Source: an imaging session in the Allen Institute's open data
# A motor cortex neuron that is most active when it earns nothing

For twenty minutes, a thirsty mouse could get water only by activating one neuron in its motor cortex. The neuron obliged on 30 of 70 trials, with bursts lasting about two seconds. Its greatest activity, however, came outside the ten seconds allowed for each attempt. Five times it entered a bout of intense activity lasting 19 to 48 seconds, during which the brain lay unusually still and the mouse never touched the spout. These bouts held more than half of the cell's total signal and brought no water. Four of them delayed the next chance to drink, because the task waited for the cell to fall quiet.

The other sampled cells took little part in the rewarded bursts, but they changed sharply when the mouse drank. Most quietened while two switched on in sequence. The session suggests that a neuron handed to an animal as a control knob already has a life of its own, tied to behavioural state, and that this can work against the task.

## The circuit and the experiment

Layer 2/3 of primary motor cortex combines input from sensory cortex, thalamus and other frontal areas, and excites the deeper neurons that carry motor commands. In ordinary behaviour it is hard to say what any one of its cells contributes. A brain–computer interface settles this by decree: one "conditioned neuron" controls the outcome. In a preprint describing this task, mice raised that neuron's activity about twofold on average within 40 trials, while most surrounding cells changed little (Daie et al., 2026, bioRxiv).

Here a female mouse, nearly nine months old, expressed the calcium indicator GCaMP6s in excitatory neurons. Nineteen hand-picked cells, 125 µm below the surface, were followed at 19 frames per second. Activity is given as ΔF/F, the percentage rise in fluorescence above a cell's resting level. It reflects firing, blurred over about a second. Three minutes of rest were recorded before the task.

Each trial began with the spout withdrawing and a sound. Whenever the conditioned neuron's fluorescence exceeded a threshold, the spout stepped closer. About eleven half-millimetre steps within ten seconds brought it into position, and a lick then released water. The neuron's signal tracked the number of steps per trial closely (correlation 0.90), and no other cell's did.

This session had an unusual addition. After nearly every trial, rewarded or not, the rig delivered blue light, typically for 2.3 seconds and for up to 8 seconds after a long wait. The records call this photostimulation and list two earlier injections, but do not name a light-sensitive protein or a target. The microscope was blind during each pulse and briefly afterwards, which hides almost a quarter of the session, including the end of most drinks.

## One neuron with two modes of activity

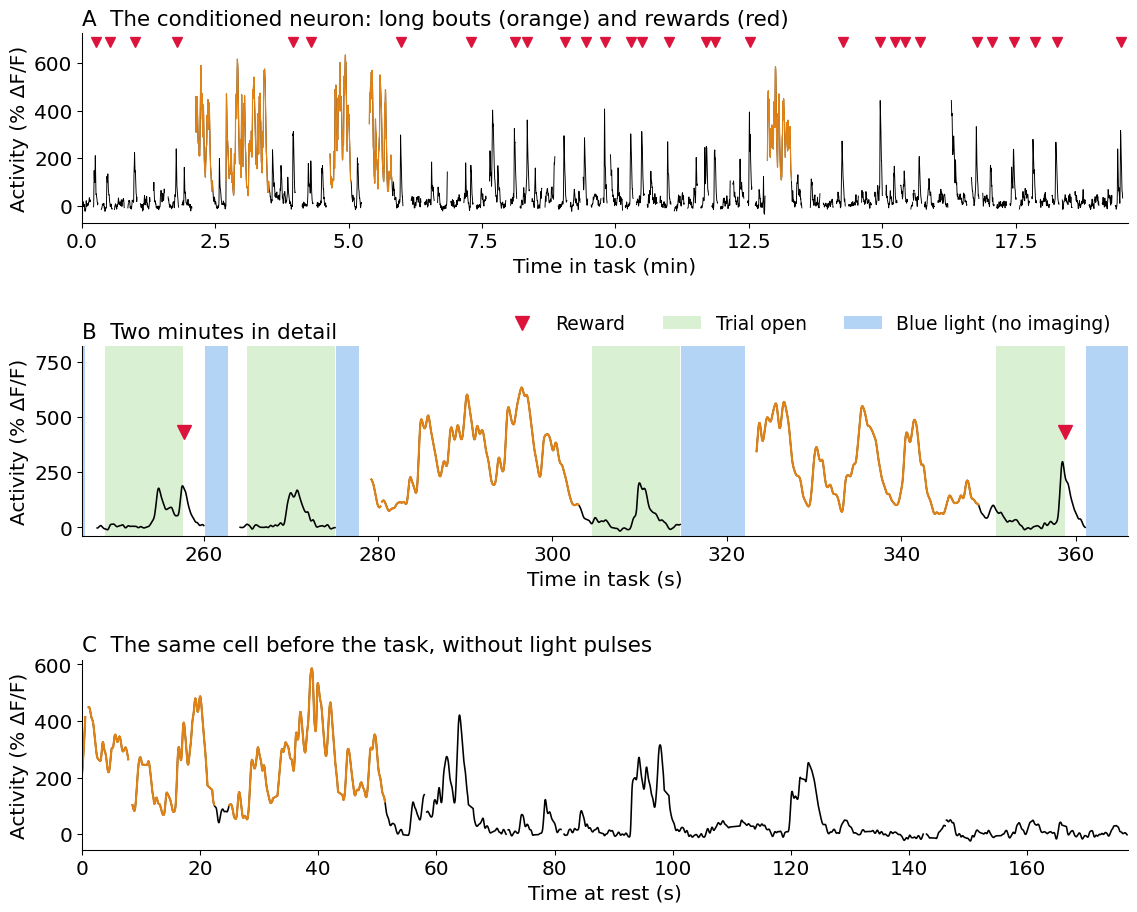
Within trials the conditioned neuron was brief. It produced 46 episodes above 100% ΔF/F, with a median length of 1.5 seconds and none longer than 4.8. Those that earned water lasted a median of 2.0 seconds and peaked near 270%. One burst often did the whole job: on half of the rewarded trials, every step of the spout fell within the final two seconds.

The five long bouts lasted 19, 48, 24, 26 and 27 seconds. The cell averaged 293% during them, against 34% during open trials, and each bout reached roughly 600%. The bouts occupied 16% of the visible time but held 57% of the cell's summed signal. All the open trials together, four times as long, held 26%. Each bout was a train of surges, so the cell was probably firing repeated bursts rather than holding a steady rate.

The rules explain part of this contrast. A trial cannot start while the cell is active, and strong activity soon ends one, so a long bout could hardly fit inside a trial. But no rule forces the cell to continue for half a minute, or to stop after a reward. And the task did not create the bouts. At rest beforehand, the same cell produced two, of 23 and 26 seconds, with barely a pause between them. It spent 35% of that rest above 100% ΔF/F, compared with 9% of open-trial time.

**The bouts followed failure, mostly early in the session.** Four came directly after a trial had timed out. The longest came during a stalled trial, in which the spout was logged as arriving but no lick followed for 70 seconds. Counting two shorter bouts of about six seconds, sustained activity followed 6 of 39 timed-out trials and none of 29 rewarded ones. This is suggestive only (p = 0.03 with the shorter bouts, 0.13 without), and most failures produced no bout. Four of the five long bouts fell within the first six minutes, each after the mouse had licked in vain at a spout one step short. Three later near misses produced none, so the bouts may reflect one passing spell rather than failure itself.

The blue light is an obvious suspect. In the six bouts that followed a timeout, the cell was quiet or nearly so before the pulse and already active when the image returned, as a rebound from inhibition would be. Across failed trials it averaged 21% just before the light and 68% just after, a rise due entirely to those six, while the population stayed level (31% and 32%). Yet the longest bout began with no pulse, and the resting bouts had none either. Longer pulses left the cell no more active than short ones. The light may have triggered some bouts, but the cell did not need it. What happened during the pulses is unknown.

## The bouts belong to a still state

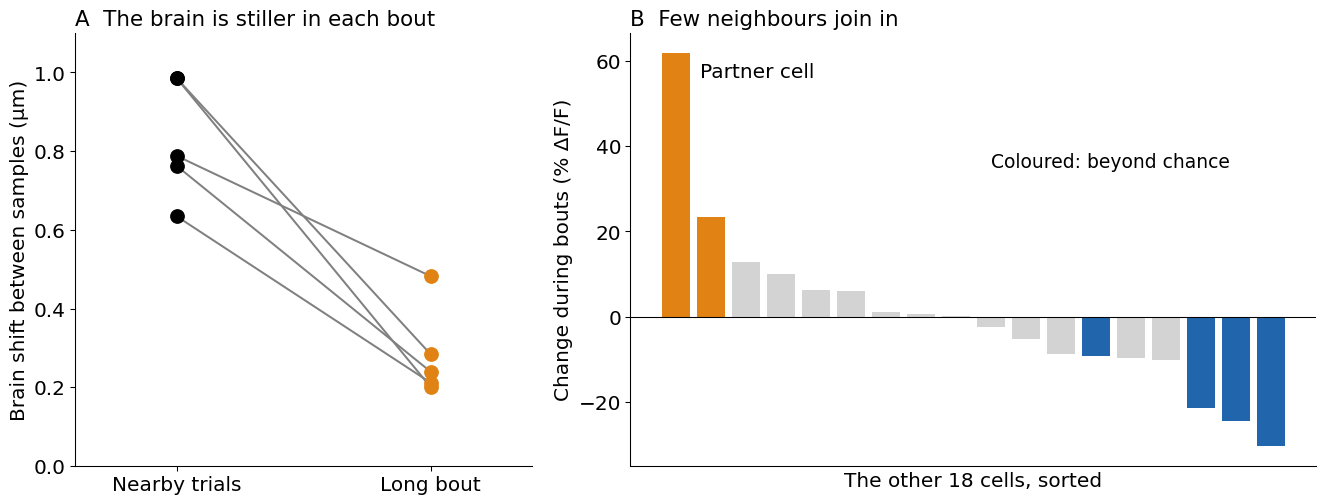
Body movements jostle the brain, so small shifts of the image give a rough measure of how much the mouse is moving. During the long bouts, the brain shifted a median of 0.28 µm between samples about a second apart, compared with 0.63 µm during trials. Every one of the five bouts was stiller than the trials around it. The single such spell at rest agreed: shifts were 0.20 µm in the first minute, when the cell was highly active, and 0.38 µm afterwards. A motion artefact would predict the reverse.

The bouts were not a general surge of the cortex. One other cell, which I will call the partner, doubled its activity from 61% to 122%. It exceeded its level in nearby trials in four of the five bouts, and it also accompanied the resting bouts. A second cell rose more modestly, though not at rest. Four cells fell by more than chance would allow, and twelve showed no reliable change. One of those twelve had joined the resting bouts even more strongly than the partner, so the company varied. Of all nineteen cells, the partner had the strongest preference for stillness, with a correlation of −0.23 to brain movement. The cell most closely tied to movement, at +0.38, was among those that fell.

Motor cortex is known to contain neurons that prefer stillness. In layer 5, some output cells fire less when a mouse moves, while others are driven harder with the help of noradrenaline (Schiemann et al., 2015, Cell Reports). A plausible reading is that the conditioned neuron and its partner play a similar role in the upper layers. When the animal settles, they may receive a sustained input or be released from inhibition. A held posture would fit equally well, and neither posture nor pupil size was available to decide.

One result shows that this is no simple stillness cell. Its short bursts within trials came with more brain movement than its quiet moments did, 0.95 against 0.60 µm. That may be the mouse reacting to the approaching spout. Alternatively, two different inputs may drive the same neuron, one during effort and one during repose.

## The rewarded bursts are largely private

In the last second before the spout arrived, the conditioned neuron rose from 31% to 174%. Some such rise is guaranteed, since it is what moves the spout. The informative part is that the other eighteen cells rose by only about 8 percentage points on average, none by more than 17, and only one was reliable on its own. It was not the partner, whose correlation with the conditioned neuron was 0.44 at rest but only 0.11 within trials. Together, the other cells predicted at most 3% of the conditioned neuron's variance in held-out stretches of the session.

The start of a trial seldom recruited the cell. Its average rise in the first second was 14 points, but came from a handful of trials (p = 0.07), and successful trials took a median of 5.5 seconds. Four other cells responded more consistently, by 12 to 27 points. They also responded on six of the seven trials that began long after any light pulse, so the response was not merely recovery from the light. Much of it was shared across the field, however, and only one cell stood clearly above that shared signal. Activity around the start did not predict success better than chance.

The strongest responder was the cell most tied to movement, so the response may reflect the mouse stirring as much as the cue. The conditioned neuron's weak response may be by design, since experimenters in this task favour such cells (Daie et al., 2026). Its bursts may have come from a small set of inputs that the other sampled cells did not share. Eighteen cells are far too few to exclude a cooperating group elsewhere in the field.

Loose coupling was the general rule. The average pair of cells had a correlation of 0.01 at rest and 0.03 in the task. Even so, the pairs that were more alike at rest tended to be more alike in the task. The two patterns correlated at 0.41 across 171 pairs (p < 0.001 against shuffled cell identities), compared with 0.68 between the two halves of the task. Part of the circuit's organisation during the task was thus already present at rest, presumably through shared inputs or local connections, though stray fluorescence shared by neighbours could contribute.

## Drinking quiets most cells and recruits two

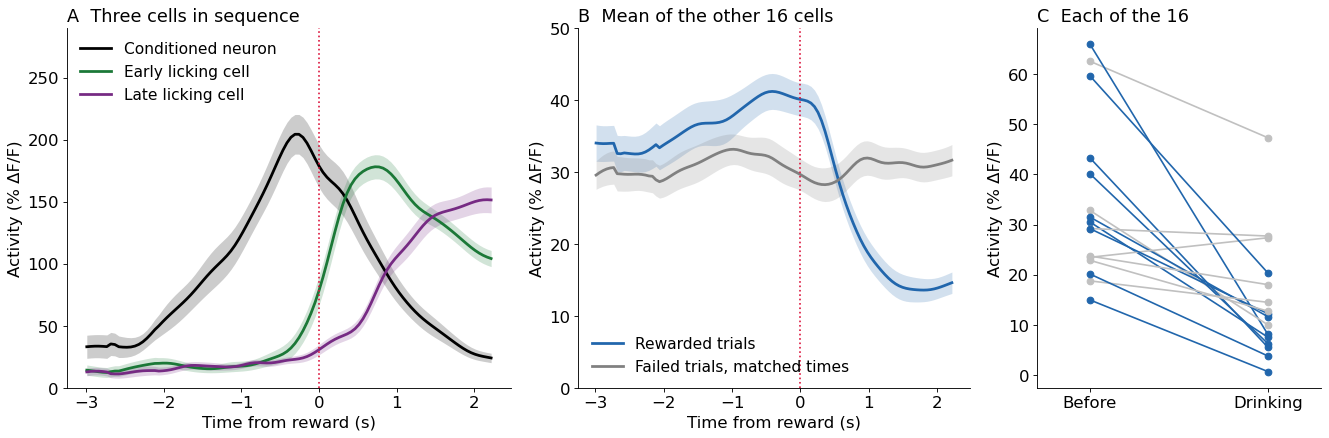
**Most sampled cells quietened at reward.** Leaving aside the conditioned neuron and the two cells described below, mean activity in the remaining sixteen dropped from 34% before reward to 15% one to two seconds after it. It fell on 28 of 30 rewarded trials and did not fall at matched times in failed trials. Fifteen of the sixteen cells had lower averages, and nine were individually reliable (blue in panel C). The partner dropped from 66% to 8%.

These signals include some background glow from surrounding axons and dendrites, which could dim all cells together. But distinct calcium events, counted after removing the shared signal, also fell, from 4.3 to 1.0 per cell per minute. The rate at matched times in failed trials was 3.5. The brain's average position changed by less than a micrometre, and two cells brightened strongly at the same moment. The drop also preceded the blue light, which began about 2.4 seconds after reward.

The conditioned neuron stopped too. Its signal decayed with a time constant of 0.9 seconds, roughly what the indicator alone would do once firing ends. Two seconds after reward it was below 100% on all 30 trials. A cell capable of half-minute bouts never sustained one into a drink.

Two mechanisms could produce this. The excitation that accompanies trying may be withdrawn once the mouse starts drinking, or drinking may recruit local inhibition. Reward is known to activate VIP-expressing interneurons throughout the cortex, and these are thought to release excitatory cells from inhibition (Szadai et al., 2022, eLife). Any such release was outweighed in most of the cells sampled here.

**Two cells went the other way.** Both increased their activity on 29 of 30 rewards, and they formed the most strongly correlated pair in the task (0.56). The early cell reached half its peak 0.1 seconds after the water was released and peaked at 0.7 seconds, near 180%. Its rise began slightly before the water, as licking usually did. The late cell reached half its peak at 0.8 seconds and was at about 150%, with no sign of decline, when the light cut off the view. The early cell led on 27 of 30 trials.

Near misses hint at what these cells signal. On six visible occasions the mouse touched the spout with her tongue when it was still a step short, and received nothing. The early cell responded every time, with peaks of 140% to 240%, compared with a median of 200% for real rewards. It therefore follows the act of licking, or the expectation behind it, and does not need water. The late cell was weaker and more variable on the five attempts that could be followed long enough, averaging about half its rewarded level. It may track sustained licking or swallowing. Dry attempts were much shorter than drinks, so a response to water itself cannot be separated from one to prolonged mouth movement. The other sixteen cells quietened on three of those five attempts, too few to say whether their quieting needs water.

## No lasting gain, against a moving target

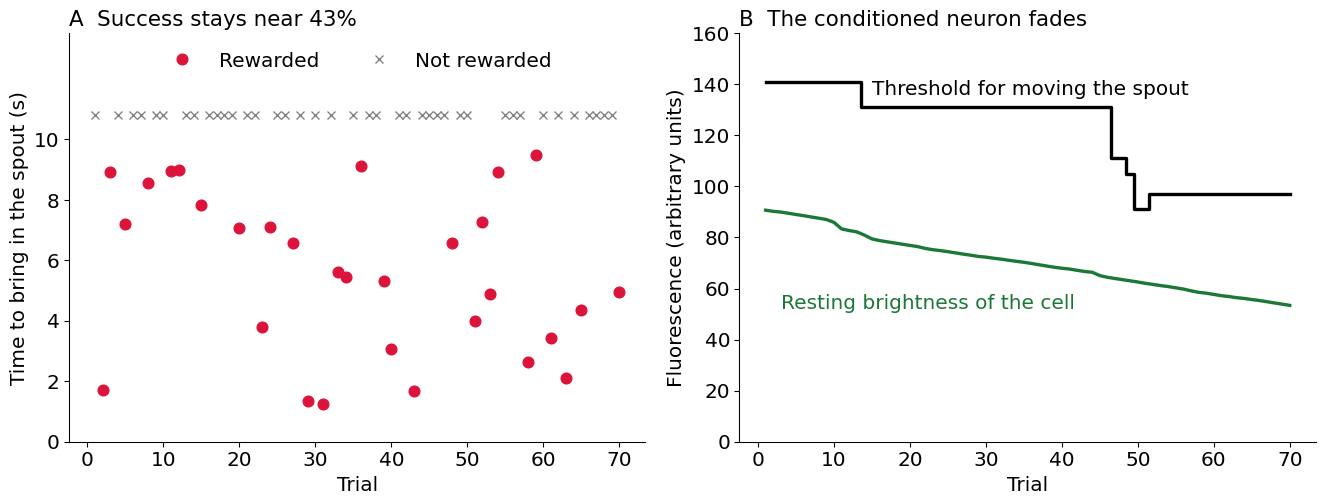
Success barely changed: 9 of 23 trials in the first third, 10 of 23 in the second and 11 of 24 in the last. The conditioned neuron averaged 27%, 41% and 36% during open trials, with no reliable trend over the whole session (p = 0.31). No other cell showed one either. Over the first 40 trials, the span the preprint examined, the conditioned neuron's activity did rise about 1.6- to 2.2-fold before falling back. Whether that rise beats chance depends on how the cell's resting level is estimated. The median time on successful trials fell from 7.8 to 5.4 to 4.9 seconds across the thirds, but this too could be chance (p = 0.16).

Whether the mouse had any control is unclear. Feeding the resting activity through the task's rule, starting from quiet moments as real trials do, would have earned water on about a quarter of attempts. The real figure was 43%, but three minutes of rest are compatible with anything from about 10% to 50%.

The task also grew harder for its first two thirds. The conditioned neuron's resting brightness faded by about 40% over the session, and the median cell's by 33%. Bleaching or a slow loss of optical clarity is the likely cause. Cells dimmed at a similar rate during the rest period, so the blue light need not be responsible. Because the threshold was set in raw brightness, the rise needed to move the spout grew from 55% on the first trial to about 100% by trial 46, despite one small early adjustment. The threshold was then lowered by roughly a quarter, returning the demand to about where it began. Steady success against a rising demand could conceal some adaptation.

This session therefore shows no lasting gain, though an early one like that reported for the task cannot be excluded. Fading, the blue light, the animal's training history and the choice of cell could all have limited learning, and there were no light-free trials to compare.

## What this session suggests

In this one mouse, nineteen cells in the upper layers of motor cortex passed through three distinguishable conditions. During trials, they were active largely independently, and the conditioned neuron gave occasional short bursts. During drinking, two cells took over and most others quietened. During some still intervals without reward, the conditioned neuron and a partner became intensely active for tens of seconds.

My guess is that the third condition made this a difficult neuron to learn with, although success hardly rose once the bouts became rare. The state that drove it best appeared when the mouse stopped moving, whereas a sound and a moving spout probably prompt her to act. The task then answered the cell's strongest activity with a delay. Choosing conditioned neurons for frequent activity and weak cue responses may favour just such cells. If so, neurons with long bouts during stillness should be learned more slowly than equally active neurons that fire with movement, a prediction that other sessions could test.

